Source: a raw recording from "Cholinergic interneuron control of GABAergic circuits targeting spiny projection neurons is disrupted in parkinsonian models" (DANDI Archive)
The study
The authors ask how striatal cholinergic interneurons, which release acetylcholine, act on GABAergic circuits targeting spiny projection neurons, and compare brain slices from healthy mice and mouse models of Parkinson's disease.

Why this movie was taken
It is one of many repeated trials, collected to compare electrically evoked acetylcholine release between control and model mice. This is a model mouse (C57BL/6 male; keywords list dopamine depletion, but the exact method is not given): mouse 2, slice 1, field 1, trial 3. A live 280 µm sagittal slice of striatum is imaged by two-photon microscopy at 920 nm. GRAB-ACh3.0 is a membrane sensor that brightens when it binds extracellular acetylcholine. Left: fluorescence, fixed contrast. Right: dF/F against the 3 s before the pulse, from -20% (black) to +150% (white). The field is a disc 50 µm across, 0.13 µm per raw pixel, enlarged 3x; black corners and the central dot are unscanned. There are 175 frames over 0 to 8.939 s, about 51 ms apart. One electrical pulse is logged at 4.95 s, from a bipolar electrode outside the field. Smoothing over 3 frames blurs timing slightly; fine flicker is photon noise. Motion and bleaching are uncorrected. Any drug treatment is not specified here.

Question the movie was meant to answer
Does extracellular acetylcholine signal change around a single electrical pulse in this field, and if so when, where and for how long?

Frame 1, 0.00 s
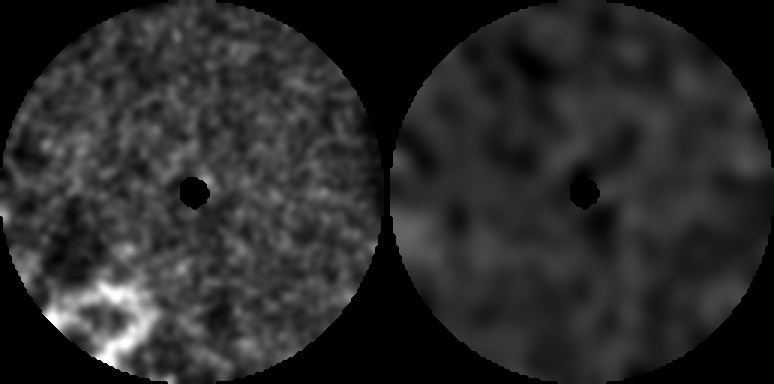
The striatal tissue here is resting, with extracellular acetylcholine at its unstimulated level, almost five seconds before the pulse. GRAB-ACh3.0, a muscarinic receptor-based sensor, sits on the plasma membrane, so the fine fluorescent mesh is neuropil: packed dendrites, axons and possibly glial processes, too fine to resolve singly. Near the field edge, one strongly expressing cell, probably a neuron, shows membrane fluorescence as a ring around a dim interior about 5 µm wide. Its brightness reflects sensor abundance more than local acetylcholine. The dim patch beside it is probably an unlabelled cell body, a vessel or a fibre bundle.

Cholinergic interneurons are a small percentage of striatal neurons, but their axons branch densely, and many fire spontaneously in slices. Acetylcholinesterase clears what they release within a fraction of a second, while nicotinic and muscarinic receptors carry the signal to GABAergic interneurons, dopamine axons and spiny neurons. Dopamine normally restrains these cells through D2 receptors, so its loss may alter release.

The pulse should excite cholinergic axons directly and test how much they release. For now dF/F averages about +7% across the field, slightly above the later reference level, with mottling that photon noise can explain. A single frame cannot tell whether that offset is sensor not yet bleached or a higher cholinergic tone, nor reveal spontaneous release.

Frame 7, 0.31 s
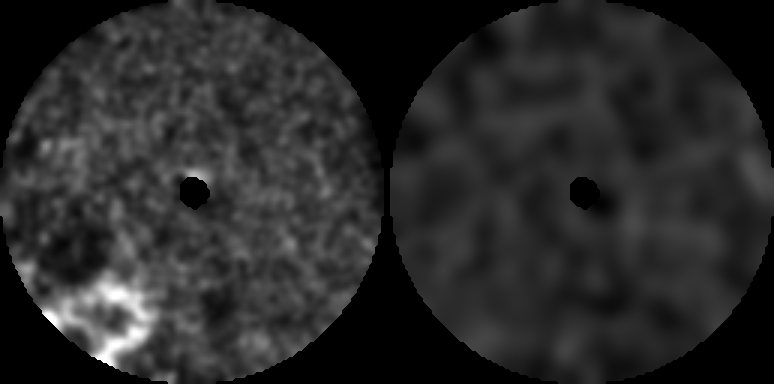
The striatal tissue stays at rest: extracellular acetylcholine shows no detectable rise or fall across the field over these 0.3 s. The dF/F mottling reshuffles from frame to frame around a steady average of about +7%, slightly above the later reference level. A faintly brighter patch near the dim, sensor-poor area fades within a few frames without spreading, so it is best treated as noise.

GRAB-ACh3.0 follows acetylcholine with a lag, so a sizeable burst from local cholinergic axons should probably have outlasted this flicker and covered neighbouring neuropil. None appears. That argues against a large synchronous release here, but not against tonic firing: scattered single-axon release could be too small to see, and steady acetylcholine would be hidden in the baseline itself.

The strongly expressing cell keeps its ring of membrane fluorescence and its position, so the tissue is stable enough for a later change to be interpreted.

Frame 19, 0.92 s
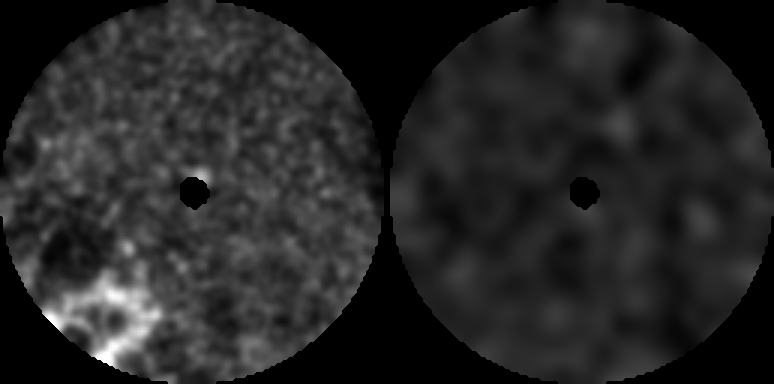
GRAB-ACh3.0 fluorescence sinks slightly across the whole field, from about +7% at 0.31 s to +3% at 0.92 s, while the striatal tissue shows no sign of a release event. The sensor probably bleaches or adapts to the light at the start of scanning, because recordings from control mice open with the same early decline. A small fall in cholinergic tone cannot be excluded from this signal alone.

The small brighter spots in the neuropil at 0.92 s were not there 0.1 s earlier, so they are no larger than the flicker between neighbouring frames and do not count as release. The dF/F reference is the 3 s just before the pulse, so the sensor is already within a few percent of its pre-pulse level. Cholinergic interneurons may still be firing: asynchronous release from their intermingled axons, quickly hydrolysed by acetylcholinesterase, would probably average into a steady signal. The strongly expressing cell keeps its membrane ring and position, so focus is holding.

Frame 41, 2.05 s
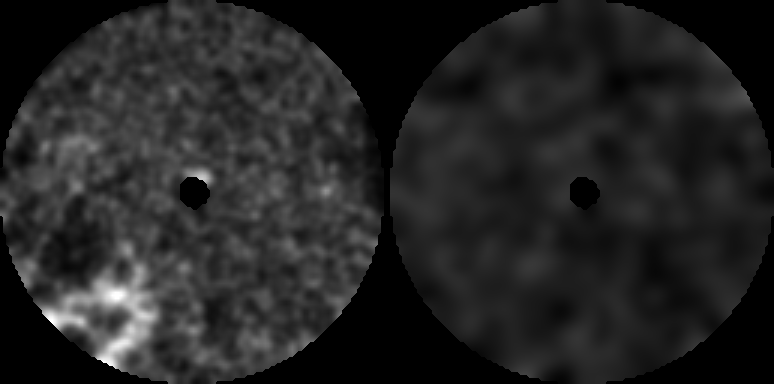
The striatal tissue stays at rest through this second, with no field-wide rise or fall in extracellular acetylcholine. The brightest GRAB-ACh3.0 patch, beside the sensor-poor area at 1.13 s, is gone by 1.28 s and never spreads into neighbouring neuropil. A similar flicker appeared there earlier, probably because dF/F magnifies photon noise where baseline fluorescence is low, rather than because that spot is a release site.

The cholinergic axons therefore show no sign of a large spontaneous synchronous discharge. A pause in their firing would, if tonic acetylcholine were high enough to occupy the sensor, probably appear as a widespread dimming, and none is resolved. Steady release balanced by acetylcholinesterase and very low release both remain possible in this model mouse.

From 1.95 s the tissue is inside the dF/F reference period, so an average near zero is now expected by construction; only departures from it are informative.

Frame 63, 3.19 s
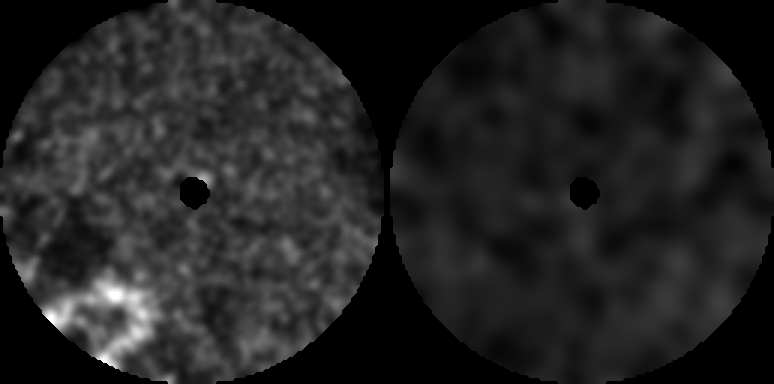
The striatal tissue remains at rest, with no visible acetylcholine transient over this 1.1 s, now within the reference period. Faint lighter and darker GRAB-ACh3.0 patches form in the neuropil and are replaced by different ones within about 0.2 s, without spreading or recurring at a fixed site, so none counts as release or a pause.

The strongly expressing cell also stays within a few percent of its reference level. Its abundant sensor gives more photons and less dF/F noise, but that does not make it the best witness: some of the sensor in so bright a cell may lie inside it or be otherwise unable to respond, so its flat trace adds little to what the neuropil shows. The field has sunk by only a point or two during this second, so bleaching is probably slow at this stage.

Cholinergic interneurons may still be firing out of step, with acetylcholinesterase keeping pace. The pulse is still about 1.8 s away, and a response would have to exceed this flicker and persist across frames.

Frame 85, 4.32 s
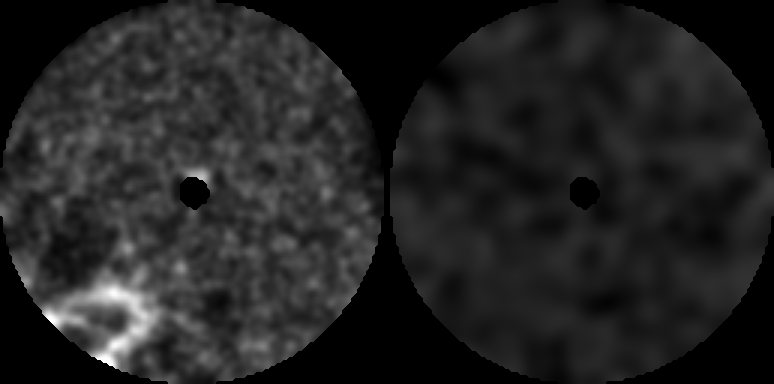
The striatal tissue is still resting just over 0.6 s before the pulse, with no sustained rise or fall in extracellular acetylcholine. The brightest GRAB-ACh3.0 spot, in neuropil at the field edge at 3.54 s, is gone by 3.75 s and does not spread, so it is no more than flicker. The strongly expressing cell keeps its membrane ring, and its dF/F stays near zero.

This quiet stretch matters for the coming test. Cholinergic interneurons carry M4 muscarinic autoreceptors, reported to be reduced after dopamine lesion (PMC11578179), through which acetylcholine can restrain its own further release. No large synchronous discharge is seen here in the last few seconds, so the axons probably meet the pulse without fresh depression from such a burst. Tonic, unsynchronised firing could still be holding release probability down, and this baseline-normalised signal would not reveal it.

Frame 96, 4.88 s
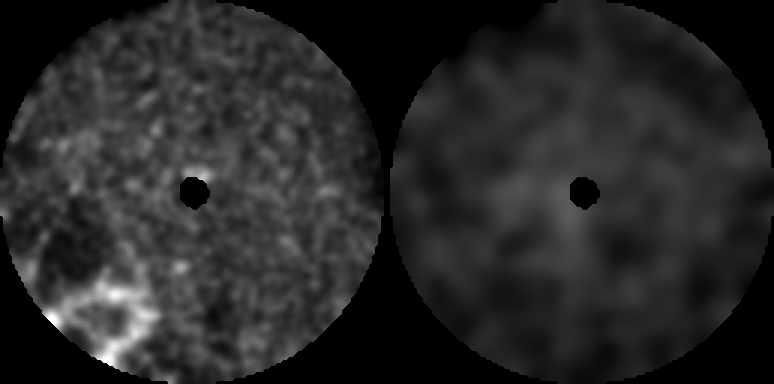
The cholinergic axons appear to begin releasing together: extracellular acetylcholine stays flat through 4.83 s, then GRAB-ACh3.0 dF/F rises at 4.88 s by about +15-20% within 9 µm of the field centre, falling off evenly with distance to almost nothing at the rim. This ordered gradient is unlike the earlier reshuffling flicker.

The rise slightly precedes the logged pulse, but three-frame smoothing mixes in the next frame, which spans it. With that smoothing undone, the field average stays flat here, so this is most likely the diluted start of the evoked response rather than spontaneous release. A direct axonal spike can trigger vesicle fusion within milliseconds, and many intermingled varicosities would lift acetylcholine over tens of micrometres.

The stronger centre need not be a release hotspot. Recordings from other fields, control mice included, show the same centre-first pattern, as expected if each scan reaches the centre after the rim, so that only the centre was sampled after the pulse. One patch at the edge dips in dF/F, but similar dips flicker along the edge throughout the baseline, so it is not evidence of a local acetylcholine fall.

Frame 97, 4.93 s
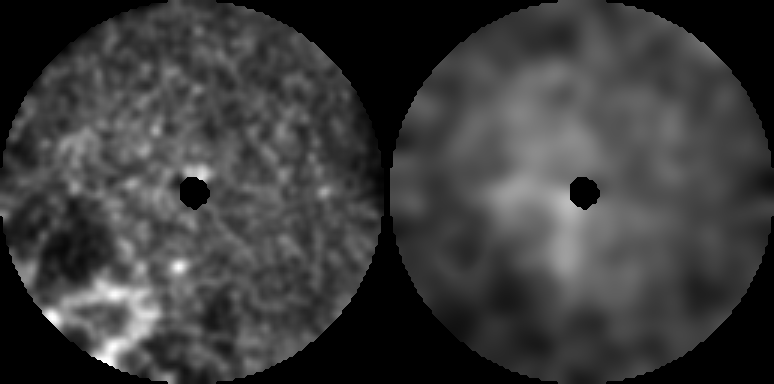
Cholinergic axons across the field are now releasing acetylcholine together: the modest GRAB-ACh3.0 rise of 4.88 s has strengthened within about 50 ms, to roughly +55-65% within 9 µm of the field centre and near +90% in the strongest patch there, but only about +20% at the rim. The field average is near +35%. The label still precedes the pulse by about 20 ms, but this frame spans the pulse and smoothing mixes in the next, so this fits evoked release and cannot give a true latency.

The signal grades outward from the centre, yet it need not be a spreading wave. A scan that reaches the centre last would show just this gradient if the pulse recruited many intermingled varicosities at once, and control recordings show it too. The patchiness within the centre could reflect denser release, sensor access or noise. The edge patch that had dipped now rises with its neighbours.

The strongly expressing cell brightens by only about +5%. Its place near the edge, sampled early in the scan, explains part of that, and sensor trapped inside the cell could dilute the rest.

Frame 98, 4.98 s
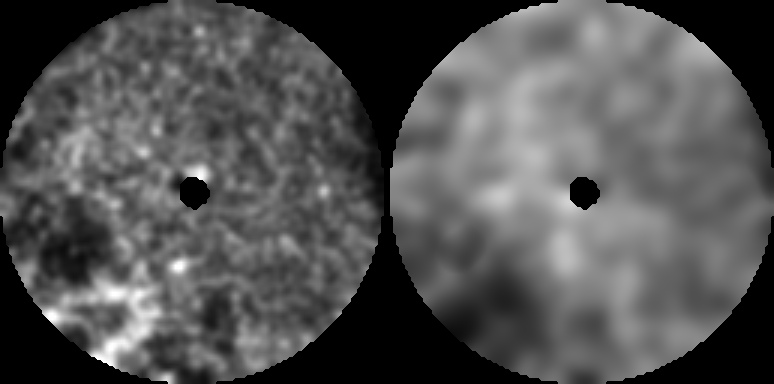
Extracellular acetylcholine keeps climbing across the neuropil and now reaches the periphery: GRAB-ACh3.0 rises to roughly +45-85% over most of the field, averaging about +65%, while tissue near the centre is near +75% and its strongest patch exceeds +110%. The rise has persisted and grown past the logged pulse, so it behaves as evoked release rather than flicker.

The rim's catching up within 50 ms, from about +20% to +57%, weakens the idea of a central hotspot. In other work, acetylcholine around single release sites spread with a length constant of about 1 µm (PMC8878708), so diffusion from one place could not fill this field; local varicosities throughout it probably released nearly together, with scan timing and smoothing delaying the apparent rise at the edge. Sensor activation may also still be catching up with release that is already over.

The strongly expressing cell joins in only weakly, by about +14% on average: the part facing the neuropil rises by about +20%, while its outer part stays slightly below zero. Sensor inside the cell, or sensor already occupied, would dilute its response; a local acetylcholine fall is unlikely.

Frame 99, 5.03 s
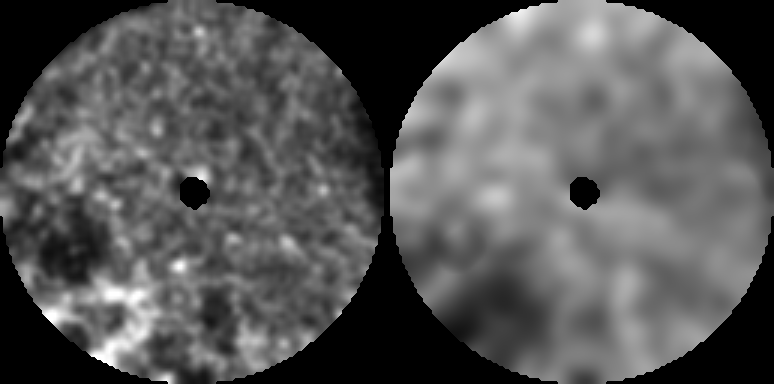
Acetylcholine signalling reaches its peak: GRAB-ACh3.0 averages about +69%, with +50-90% across most of the neuropil, still rising toward the periphery while the tissue beside the field centre levels off or dims slightly. Averaged by distance, centre and rim now match at about +67-69%, and parts of the edge reach about +120%, so the early central lead probably reflected scan timing more than denser release there.

One pulse normally drives only a brief burst of vesicle fusion, so release is probably largely over. The slowing rise would then reflect sensor still binding acetylcholine while acetylcholinesterase removes it; continuing asynchronous release cannot be excluded.

A patch a few micrometres wide, about 11 µm from the centre, holds near +110%. It could mark nearby varicosities or well-exposed sensor, but smoothing makes adjacent frames share data, so its persistence is weak evidence. The strongly expressing cell reaches only about +17%, a weak response that has grown with the neuropil's and so is probably real; its abundant sensor may include a large pool that acetylcholine cannot reach.

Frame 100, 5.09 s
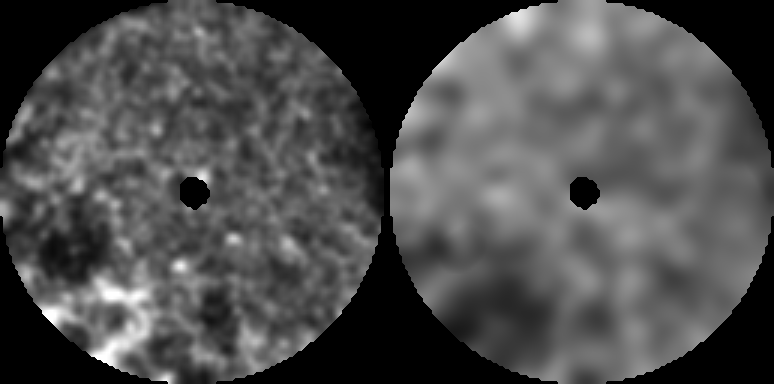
Acetylcholine signalling has passed its peak: clearance now outpaces any remaining release. GRAB-ACh3.0 dims across most of the neuropil for the first time since the pulse, from an average of about +69% to +57%. The peak therefore fell within about 0.1 s of the logged pulse, as expected if one axonal spike drives a brief burst of vesicle fusion that is not sustained.

Acetylcholinesterase is probably hydrolysing the transmitter throughout the field, since the fall is widespread rather than spreading inward or outward. Free acetylcholine has probably fallen further than the sensor shows, because fluorescence lags while ligand unbinds. Bleaching is unlikely to explain so quick a drop after the stable baseline.

The patch about 11 µm from the centre falls to about +90-95% with its surroundings, so it shows no sign of prolonged local release. Part of the edge stays brighter, perhaps because it is sampled at a different time in the scan. The strongly expressing cell slips from about +17% to +15%, so its weak response is also past its maximum.

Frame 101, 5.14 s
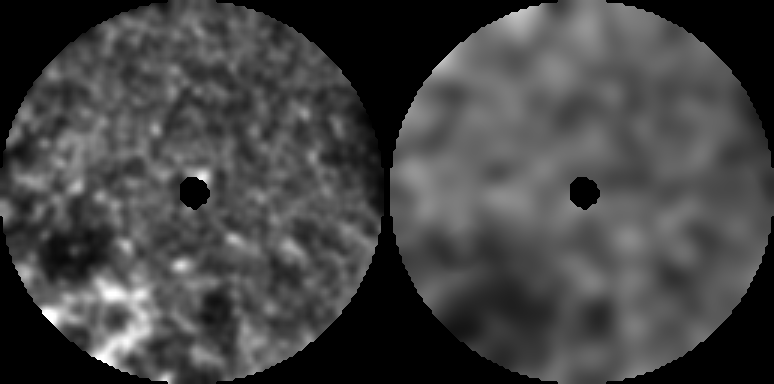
Acetylcholine signalling keeps falling, and the cholinergic axons show no second round of release. GRAB-ACh3.0 drops across most of the neuropil to roughly +30-60%, losing about a fifth of its response in 50 ms. With two successive declines, the signal is now in a decay phase rather than flickering around a plateau.

The fall is again widespread, with no clearing front. If release extended well beyond this 50 µm field, as its near-uniform rise suggests, diffusion across the field would only exchange acetylcholine between similarly filled regions, so hydrolysis by acetylcholinesterase probably does most of the clearing, though short-range diffusion away from each varicosity also contributes. In other striatal slices, inhibiting the enzyme prolongs the decay of this same sensor and triples the area of its response (PMC13449880). A decay this quick would be unexpected if the enzyme were strongly inhibited, although unbinding from the sensor also shapes it.

The patch about 11 µm from the centre fades to about +70-75% along with its surroundings, further weakening any case for prolonged local release. A small edge area stays brighter, but scan timing could explain that. The strongly expressing cell fades in step, to about +10%.

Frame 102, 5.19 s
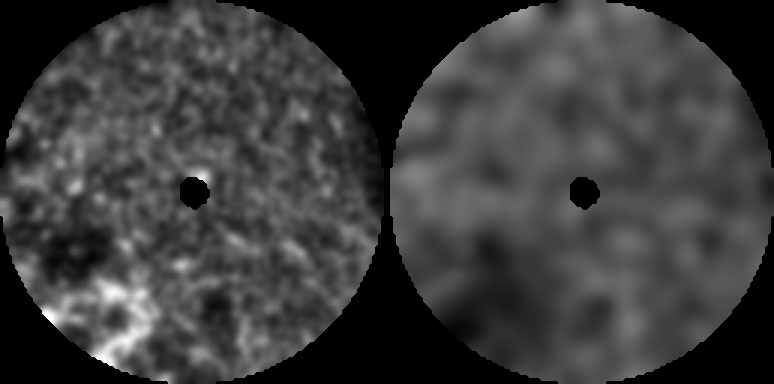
Acetylcholine signalling continues to decay at a similar proportional rate, with no sign of renewed release from the cholinergic axons. GRAB-ACh3.0 falls across most of the neuropil to roughly +20-45%, about half its level near the peak only 0.15 s or so earlier. The fall over this interval is again about a quarter of the remaining response, as expected if clearance and ligand unbinding act on what is left after release has ended.

Because the sensor lags its ligand, free acetylcholine has probably dropped at least this fast, which fits active acetylcholinesterase. Nicotinic receptors on nearby GABAergic interneurons would therefore see a shorter acetylcholine pulse than this trace suggests, though their activity is not imaged.

The small edge area that stayed brighter now drops to about +60%, so it held no lasting release. The strongly expressing cell falls to about +5%, with its outer part about 10% below zero, a dip within the range of edge flicker.

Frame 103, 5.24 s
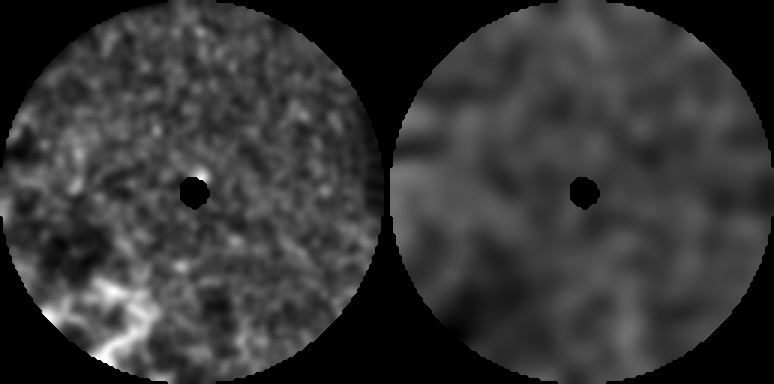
Acetylcholine signalling keeps decaying across the neuropil, and the cholinergic axons show no renewed release. GRAB-ACh3.0 falls to roughly +15-35% over most of the field, averaging about +24% and losing just over a quarter of the remaining response in 50 ms, so the signal now halves in roughly 0.13 s. The proportional loss has not slowed since the peak, as expected if release has ended and hydrolysis by acetylcholinesterase, ligand leaving the sensor, or both set the pace; the trace cannot say which.

The decay also sets a limit on the sensor, which must release acetylcholine at least this quickly here. Even so, a large pre-pulse discharge would have spanned several frames and should have been seen.

A patch near one edge stays slightly brighter, but the remaining response is now close enough to the flicker that this need not mean slower clearance. The strongly expressing cell averages only a few percent above zero, having followed the neuropil down on a smaller scale.

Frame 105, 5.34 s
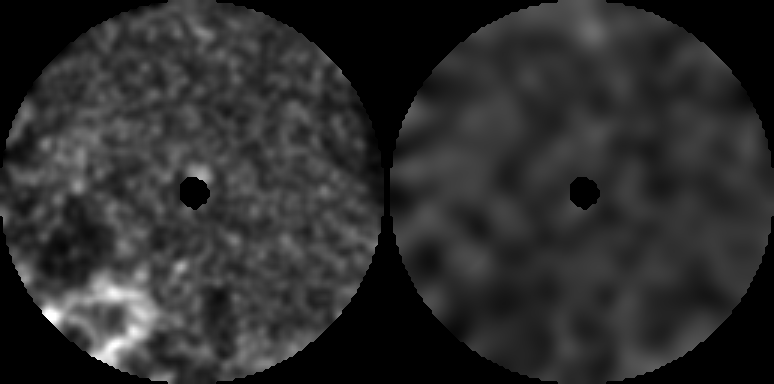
The striatal tissue has cleared most of its evoked acetylcholine signal, and the cholinergic axons still show no renewed release. GRAB-ACh3.0 falls to roughly +5-20% across most of the neuropil, about half its level 0.1 s earlier, so the decay is at least as quick as before. No slow second phase is visible yet, as might appear if asynchronous release continued or acetylcholinesterase were overwhelmed. The remaining patches are only about as strong as the flicker, so they cannot be read as sites of slower clearance.

The strongly expressing cell, at about +3%, now differs little from its surroundings in dF/F, mainly because the neuropil has come down to meet it. Its membrane ring has held its place to within a fraction of a micrometre throughout the response, so movement is unlikely to be the main reason it brightened so little. A large share of sensor that acetylcholine cannot reach or further activate remains likelier.

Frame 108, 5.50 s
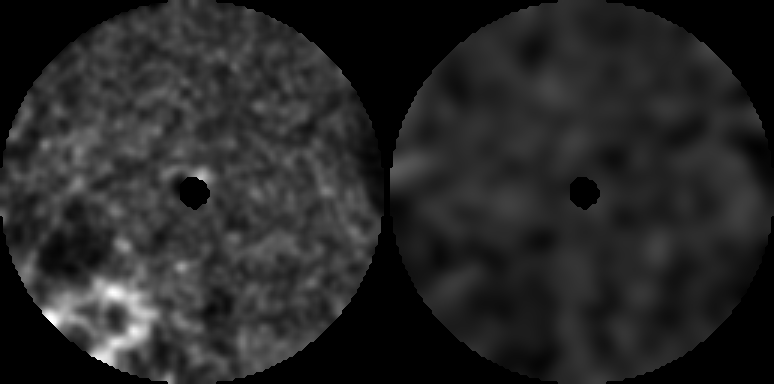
The striatal tissue has almost finished clearing the evoked acetylcholine: GRAB-ACh3.0 slips from an average of about +13% to +6% across the neuropil, so the sensor is close to its pre-pulse level about half a second after the pulse. The fall is slower in absolute terms, as expected when little response remains to lose. Noise now hides whether the last few percent follow the same decay or a small slow tail of release or unbinding.

The cholinergic axons show no rebound discharge. Nor does the field dip clearly below baseline, as it might if the interneurons paused and tonic acetylcholine normally occupied the sensor, but a pause could still be masked by the residual signal.

Part of the edge opposite the strongly expressing cell darkens in both fluorescence and dF/F. Edge patches dip this far from time to time before the pulse as well, so flicker or scan disturbance is likelier than local acetylcholine loss.

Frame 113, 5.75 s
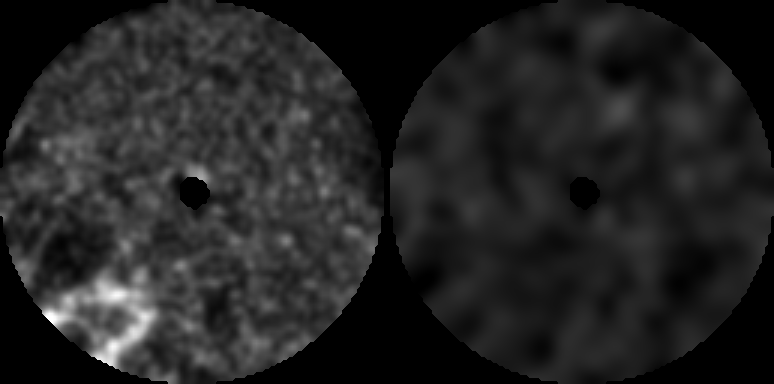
The striatal tissue is essentially back at its pre-pulse acetylcholine signal about 0.8 s after the pulse. GRAB-ACh3.0 drifts from about +6% to within a percent or two of zero on average across the neuropil, and reshuffling flicker again dominates. The brighter spot about 12 µm from the field centre at 5.75 s was not established 0.1 s earlier and does not count as renewed release.

The absence of a lasting plateau means any late asynchronous release is small or cleared as fast as it appears, so acetylcholinesterase is probably keeping pace. In other work, cholinergic interneurons can pause after a synchronous discharge. No sustained field-wide dip below baseline is resolved here, but that does not exclude a pause: if tonic acetylcholine barely occupies the sensor, silencing these cells would change little.

The edge that had darkened moves back toward baseline in dF/F, as flicker or a passing scan disturbance would, rather than a lasting local acetylcholine loss. The strongly expressing cell stays near zero.

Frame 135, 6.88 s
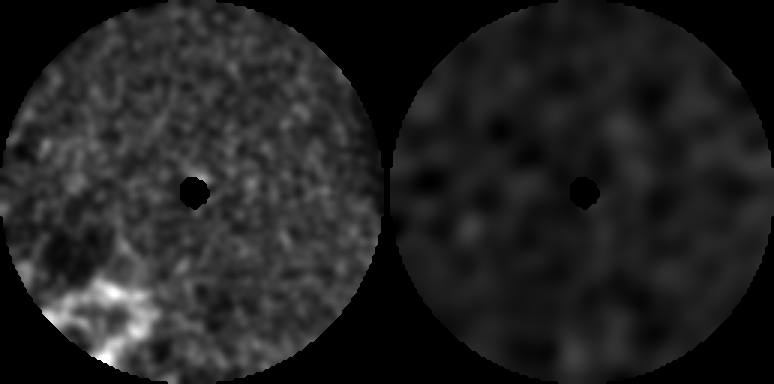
The striatal tissue stays at its pre-pulse acetylcholine signal for this further 1.1 s, with no delayed release. GRAB-ACh3.0 dF/F sits at or marginally below zero across the neuropil, and its small bright and dark spots change places between frames. The spot near the field centre at 5.75 s is gone by 5.96 s, and the one near the sensor-poor area at 6.88 s was not established at 6.68 s.

In other work, cholinergic interneurons can pause for hundreds of milliseconds after synchronous excitation and then fire a rebound. Neither a sustained field-wide dip nor a later rise is resolved here, although weak or unsynchronised changes in firing would be lost in the noise. Any slight deficit could equally be bleaching.

The strongly expressing cell keeps its membrane ring and position, so the return to baseline probably reflects cleared acetylcholine rather than lost focus. Recovered baseline does not mean the axons have recovered their capacity to release; only a second pulse could test that.

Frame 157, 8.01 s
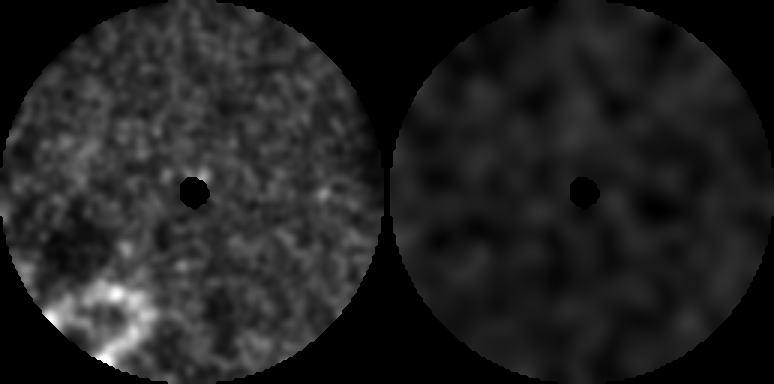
The striatal tissue shows no transient change in extracellular acetylcholine over this 1.1 s, and three seconds after the pulse the cholinergic axons have produced no second synchronous release. GRAB-ACh3.0 dF/F stays marginally below zero, and brighter patches, such as the one near the field centre at 7.45 s, do not hold their place or spread through the neuropil.

This long quiet stretch strengthens an earlier reading. In about 8 s the field has had only one field-wide rise, and it coincided with the pulse, so the rise first seen at 4.88 s was very probably evoked rather than a spontaneous discharge.

The slight deficit deepens a little, from about -1.5% to nearly -3%. The sensor had been losing signal slowly before the pulse too, and control recordings also end slightly below zero, so bleaching is the likeliest cause, but this signal cannot exclude a small fall in cholinergic tone. The strongly expressing cell keeps its membrane ring, so lost focus is unlikely to be hiding a response.

